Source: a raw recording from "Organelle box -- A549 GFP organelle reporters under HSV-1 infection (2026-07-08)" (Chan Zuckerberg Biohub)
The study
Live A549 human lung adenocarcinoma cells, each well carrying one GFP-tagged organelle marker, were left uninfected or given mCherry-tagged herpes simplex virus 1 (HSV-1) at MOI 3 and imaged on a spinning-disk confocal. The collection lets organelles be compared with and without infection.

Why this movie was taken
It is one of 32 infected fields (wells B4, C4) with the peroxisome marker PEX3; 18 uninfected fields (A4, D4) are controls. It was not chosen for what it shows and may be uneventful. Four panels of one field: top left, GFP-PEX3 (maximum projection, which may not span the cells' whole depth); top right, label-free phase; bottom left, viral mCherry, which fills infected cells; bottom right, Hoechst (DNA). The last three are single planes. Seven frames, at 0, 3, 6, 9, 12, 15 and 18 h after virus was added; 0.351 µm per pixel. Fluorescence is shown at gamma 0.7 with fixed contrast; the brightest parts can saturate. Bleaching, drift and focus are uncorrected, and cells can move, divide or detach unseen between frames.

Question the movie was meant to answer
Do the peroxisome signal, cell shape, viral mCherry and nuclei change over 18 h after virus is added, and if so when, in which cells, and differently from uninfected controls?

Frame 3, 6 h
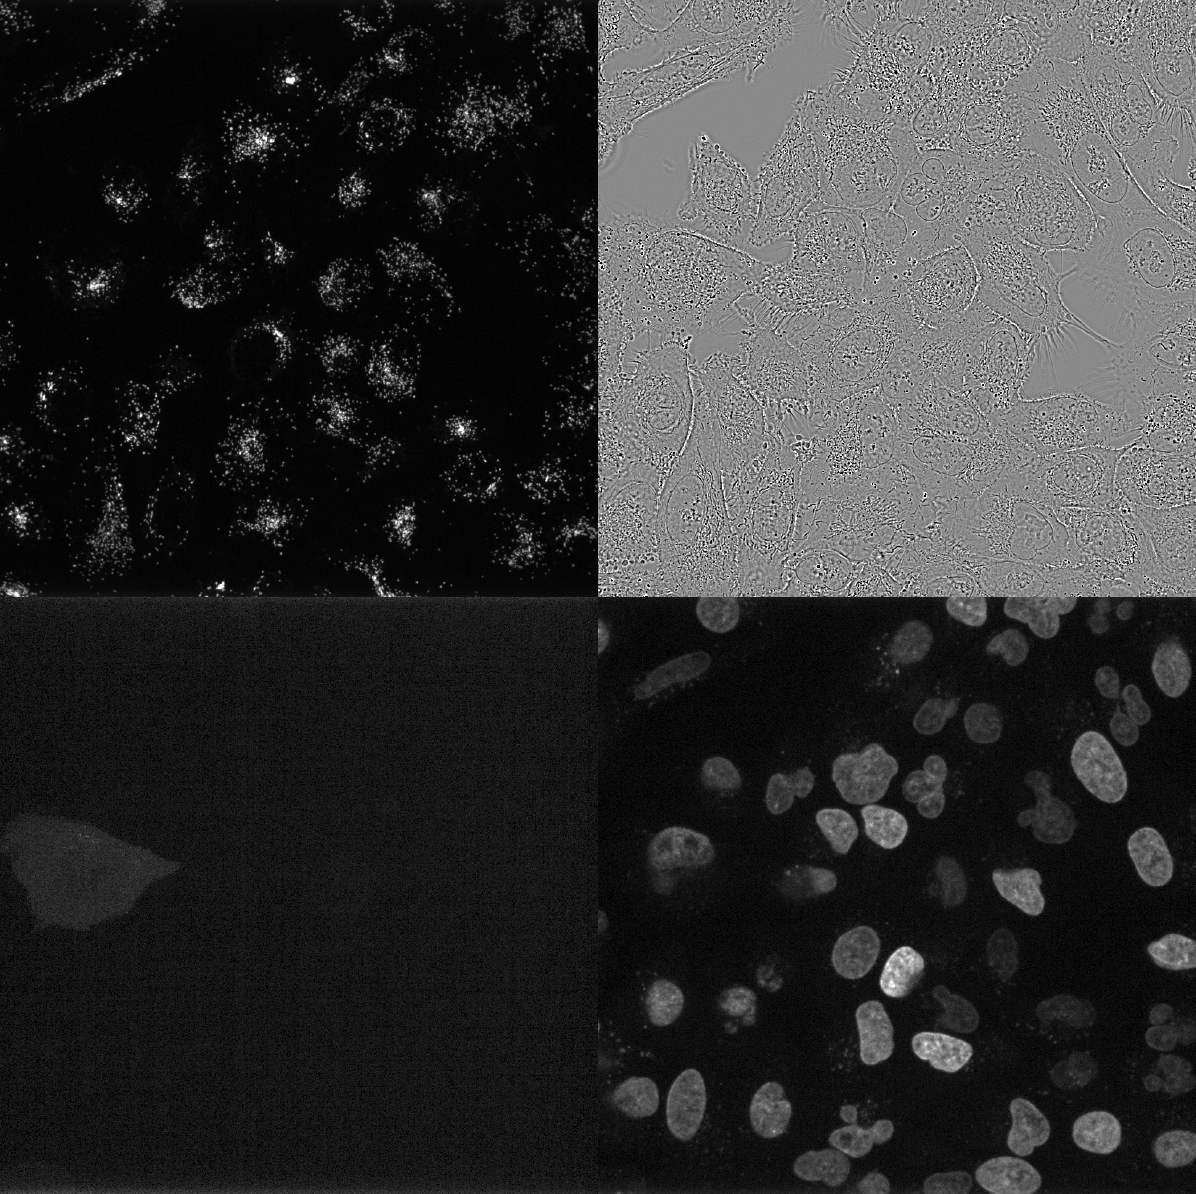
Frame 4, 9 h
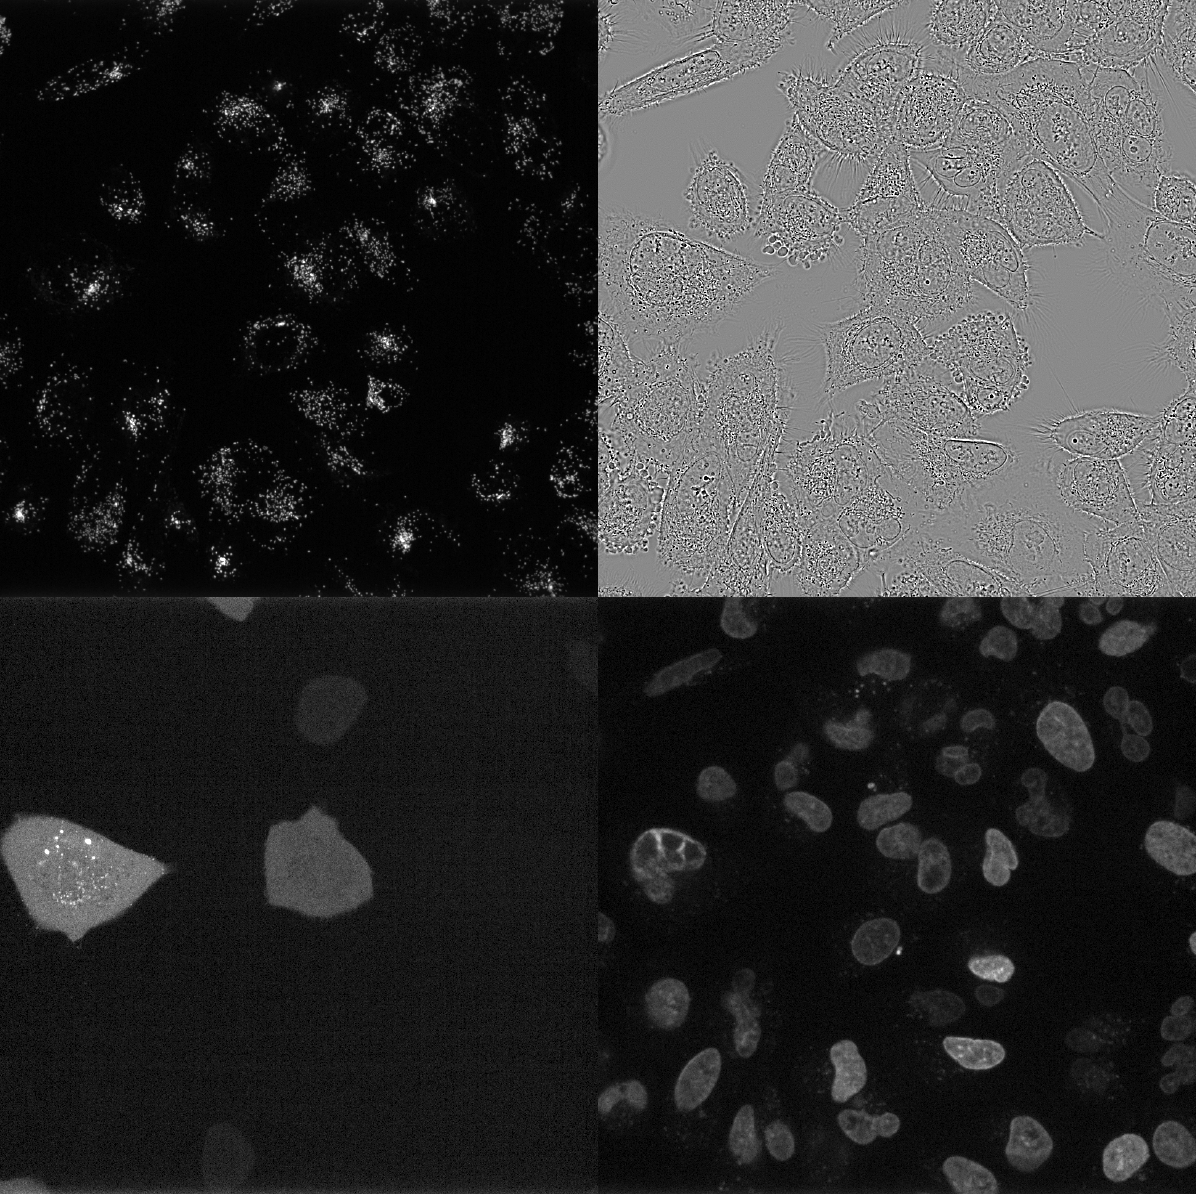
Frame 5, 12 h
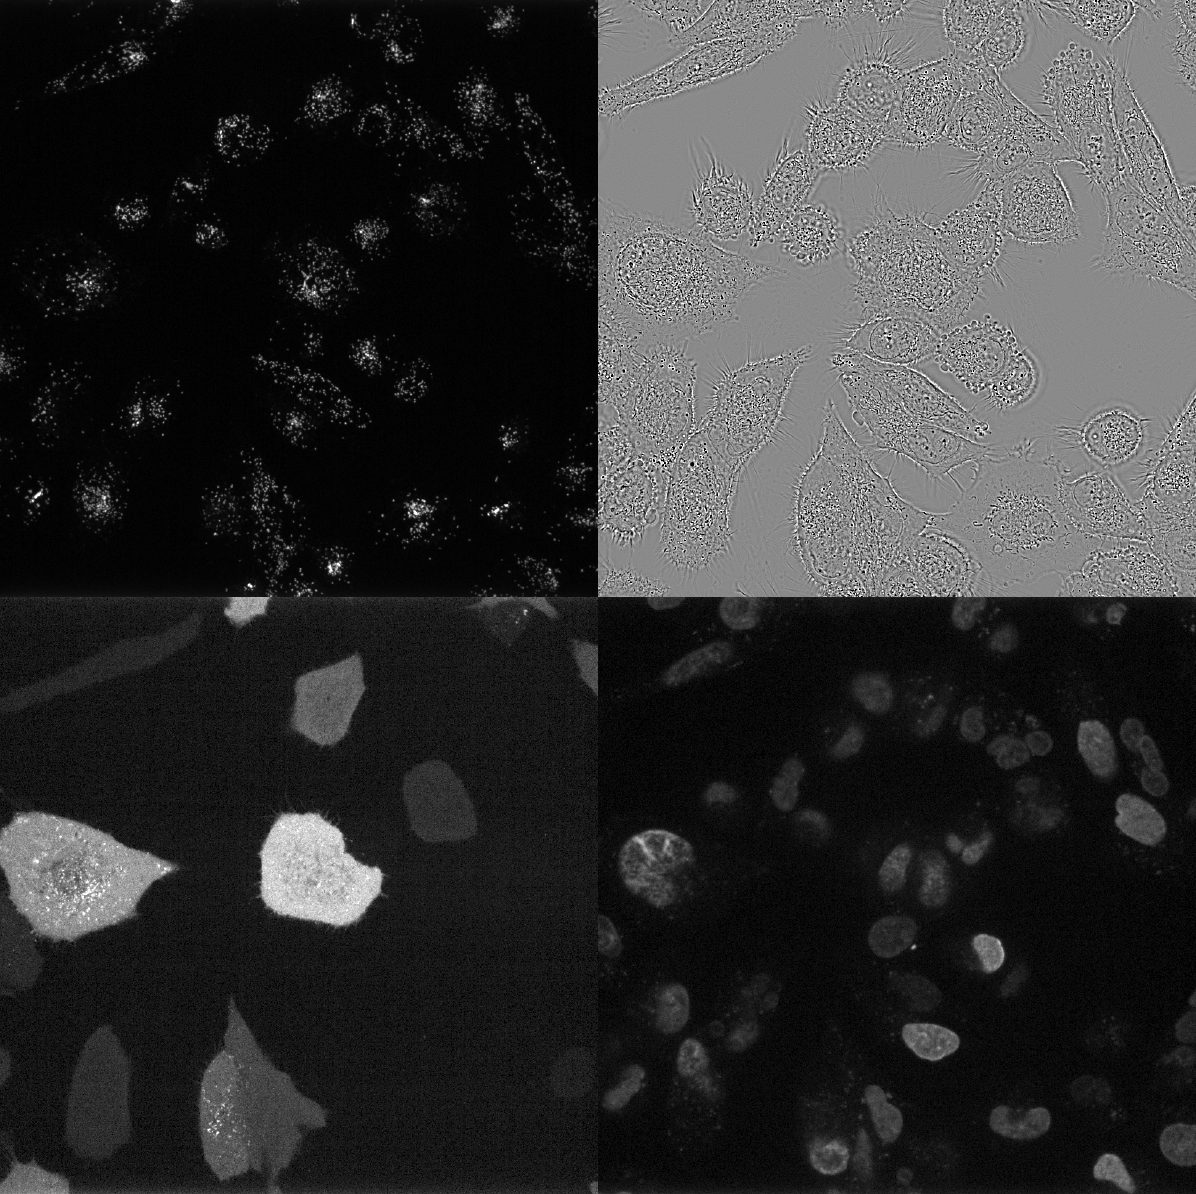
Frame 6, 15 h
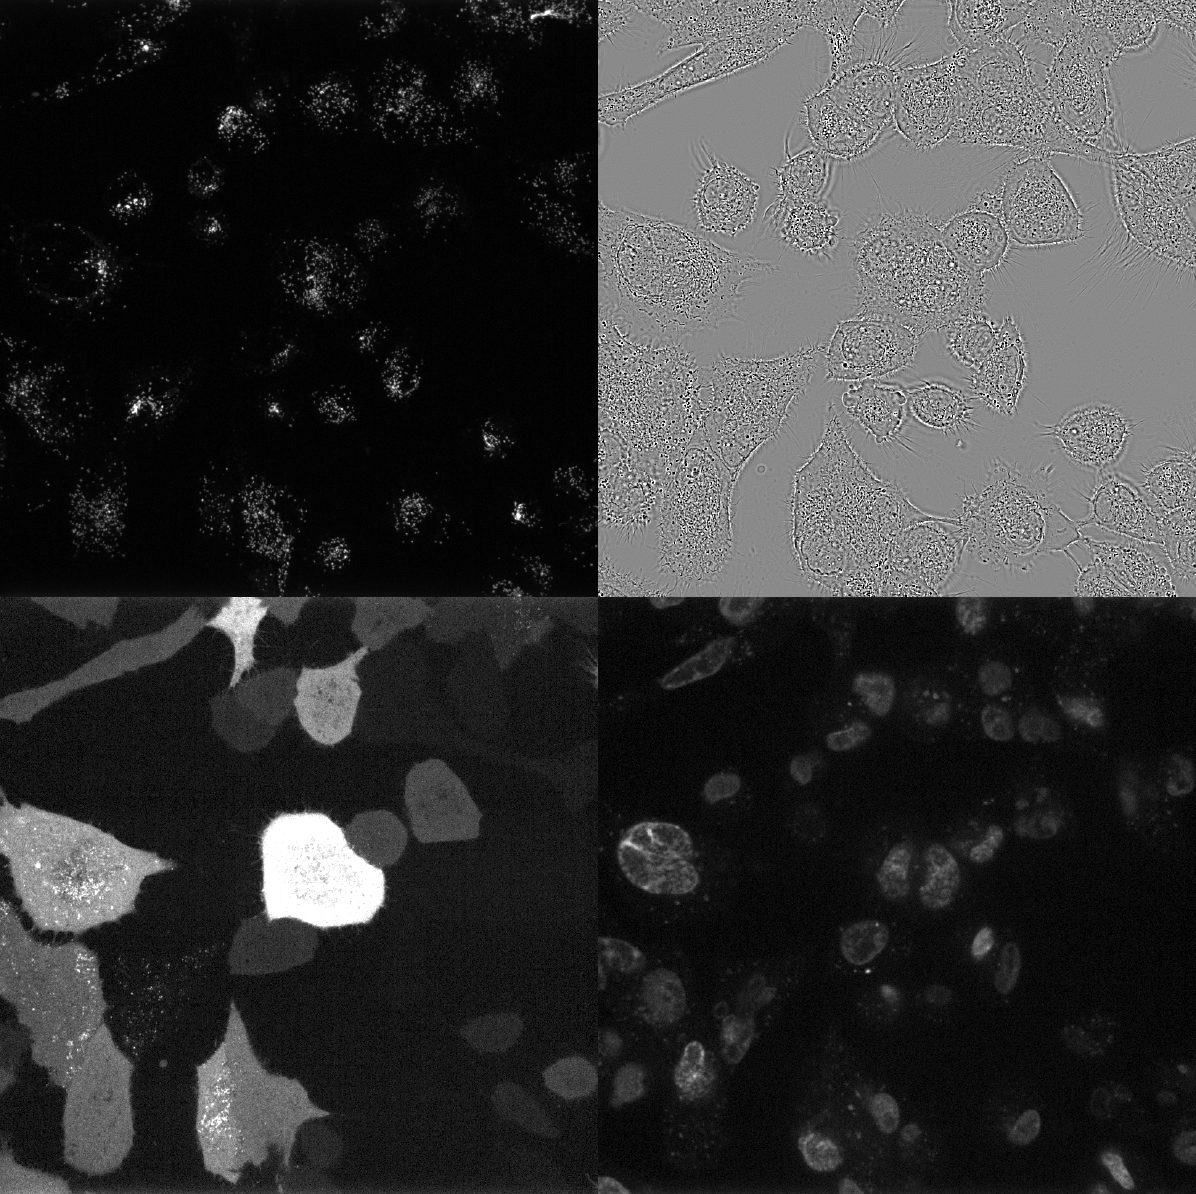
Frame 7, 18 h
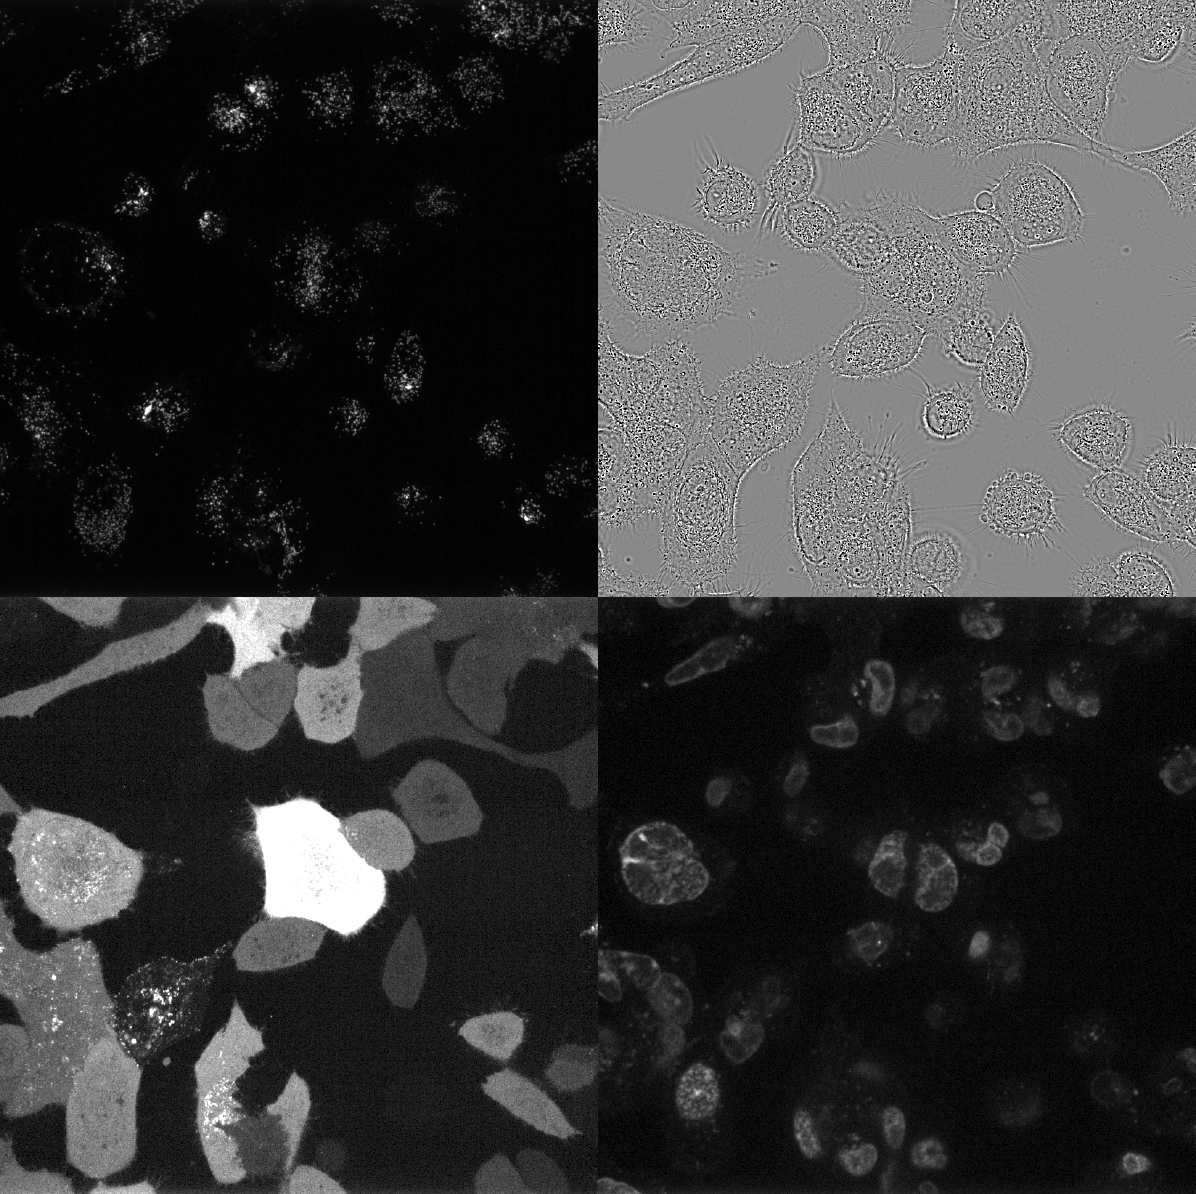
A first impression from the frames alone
Cells contract and bleb without detectable viral reporter, while the brightest infected cells stay spread. Seen: the sheet opens from 9 h, and several contracted or blebbing cells show no mCherry then. Some still show none at 18 h, while the brightest cell stays broad and attached. The notes report that uninfected fields closed under the same imaging and that another infected field opened before mCherry was detectable. Inference: contraction is uncoupled from reporter output. It could come from abortive or silenced infection, innate signalling or death in cells that block expression, a bystander signal, or something in the inoculum. If reporter-negative cells retract because they resist the virus, mCherry-based scoring would miss a major response.

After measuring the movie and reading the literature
Herpes-exposed sheets open before most cells glow
In four of four fields given herpes simplex virus, and neither of two uninfected fields, the lung-cell sheet began to open 6 to 12 hours after virus was added, when at least half of the cells showed no red virus signal; most nuclei were red by 18 hours, and whether the rest were infected was not tested.

What cannot be tested comes first: no ICP4 stain, death marker, inactivated virus or documented mock inoculum is available, so this movie cannot show whether a dark cell is infected. Per-cell links across 3 h steps are by eye.

In the main movie the A549 sheet held near 0.95 coverage to 6 h, then fell to 0.89 at 9 h and 0.76 at 18 h. At 9 h, 50 of 60 nuclei were reporter-negative; by 18 h 84% were positive. Four of four infected fields opened, B4_3 by 6 h with 0 of 50 nuclei positive, C4_14 mainly at 12 h with 46% positive. Two of two uninfected fields closed.

I then asked which cells border newly bared area. At 9 h reporter-negative cells do so about in proportion to their abundance in three fields, as expected if contraction ignores reporter state. At 15 and 18 h they are over-represented in four of four fields (main: 0.62 vs 0.45, 0.44 vs 0.30). That goes against pure lag, although thin dim edges could contribute.

Of eleven hand-linked gap-edge cells, five became clearly positive; in three of these five a clear fall in territory came first. Three ended faint or marginal, and three stayed at background, of which one halved in territory and one did not shrink from 9 h. The brightest named cell stays spread but overlies two nuclei, and brightness and territory are uncorrelated among 92 nuclei.

The best explanation is that most contracting cells are infected before this reporter is visible. The nearest paper opened, PMC7948757, shows asynchronous stages at MOI 3 and rounding as gC-mCherry appears; PMC6249643 reports CPE from 8-10 h. What is left as new is only the order, sheet opening before most reporter, in these cells. The persistent dark minority could be abortive, dying, bystander or late; abortive cells are known. 

Could processing make it? mCherry and Hoechst are single planes and the display is gamma-compressed, so weak or out-of-plane reporter can be missed; 2 of 44 negative nuclei at 18 h sat in positive territory. Sheet opening is in phase and does not depend on this; the GFP projection plays no part. Row crosstalk was subtracted.

In these four fields, mCherry-negative does not mean unaffected, so early reporter-negative cells are poor uninfected controls. Imaging past 18 h with ICP4 and caspase staining would separate late from never.

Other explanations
1. Abortive or silenced infection, or death, in a minority (about 35% for the persistent negatives). For: T5 blebs and halves while dark; T8 keeps a compact bright nucleus; late excess of negatives at new gaps; abortive infection is reported. Against: the record ends at 18 h; T3 does not shrink from 9 h; no death or ICP4 marker.
2. Bystander response or mechanical pull from neighbours (about 25% as a contributor). For: late excess at gaps; negative nuclei have more gap contact (12.3 vs 6.1, p 0.0017, pooled and not independent); altered neighbours reported. Against: B4_3 opens with no positive nucleus in view, though positive cells may lie outside the field.
3. Inoculum or virion components without new viral expression (about 20%). For: 6 h opening in B4_3. Against: none decisive; a plaque study found shutoff cells morphologically normal, in a different setting. Mock inoculum is not documented.
4. Well position, phototoxicity or plating (about 10%). Against: both uninfected wells closed under the same imaging. Only two wells per condition.
5. Detection or projection artefact (about 10%). mCherry and Hoechst are single planes and the display is gamma-compressed, so weak or out-of-plane reporter may be missed; in 2 of 44 negative nuclei at 18 h the surrounding territory was positive. GFP projection does not enter the result. Phase opening cannot arise from mCherry handling.

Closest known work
Nearest: PMC7948757 (opened, passages). eYFP-ICP0/gC-mCherry HSV-1; mixed stages at MOI 3; rounding usually in stage 3, when gC-mCherry appears; stage 4 cells round with blebbing and thin protrusions. Same: asynchrony, rounding, blebbing. Left as new: in A549 with this unspecified mCherry, sheet opening begins before the reporter in most cells, with matched uninfected fields.
PMC6249643 (opened, passages): HSV-1-GFP (CMV promoter), HeLa, MOI 10; CPE from 8-10 h. Same timing; no per-cell order of contraction and reporter in the passages read.
PMC6570482 (opened, passages): abortively infected minority; contraction not addressed in passages read.
PMC10374626 (opened, passages): altered neighbours; smaller rounder cells with higher viral expression; fixed cells.
PMC10317221 (opened, passages): VP22-deleted virus gave GFP-positive cells without CPE; opposite direction.
PMC6070287 (opened, passages): shutoff in cells with little or no viral antigen, morphologically normal.
PMC5676043 (opened, passages): CFP reporter with timing like ICP4. PMC2882321 (opened): only a reference-list hit.

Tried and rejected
Whole-panel mCherry median as positivity: tracks background, replaced by per-nucleus corrected values.
Uncorrected mCherry: row crosstalk makes gaps look positive.
Brightness-protects-spreading: no correlation.
Negative cells simply smaller than positive: not found (p 0.086, direction opposite).
Pure lag, predicting no excess of negatives at new gaps: holds at 9 h in 3/4 fields, fails at 15 and 18 h in 4/4.
All linked cells shrink after 9 h: not so, T3 does not.
Nuclear counts vary between frames, so fractions are approximate. PEX3 and Hoechst dimming in negative cells was not used as proof: focus, height and well differences are uncontrolled.

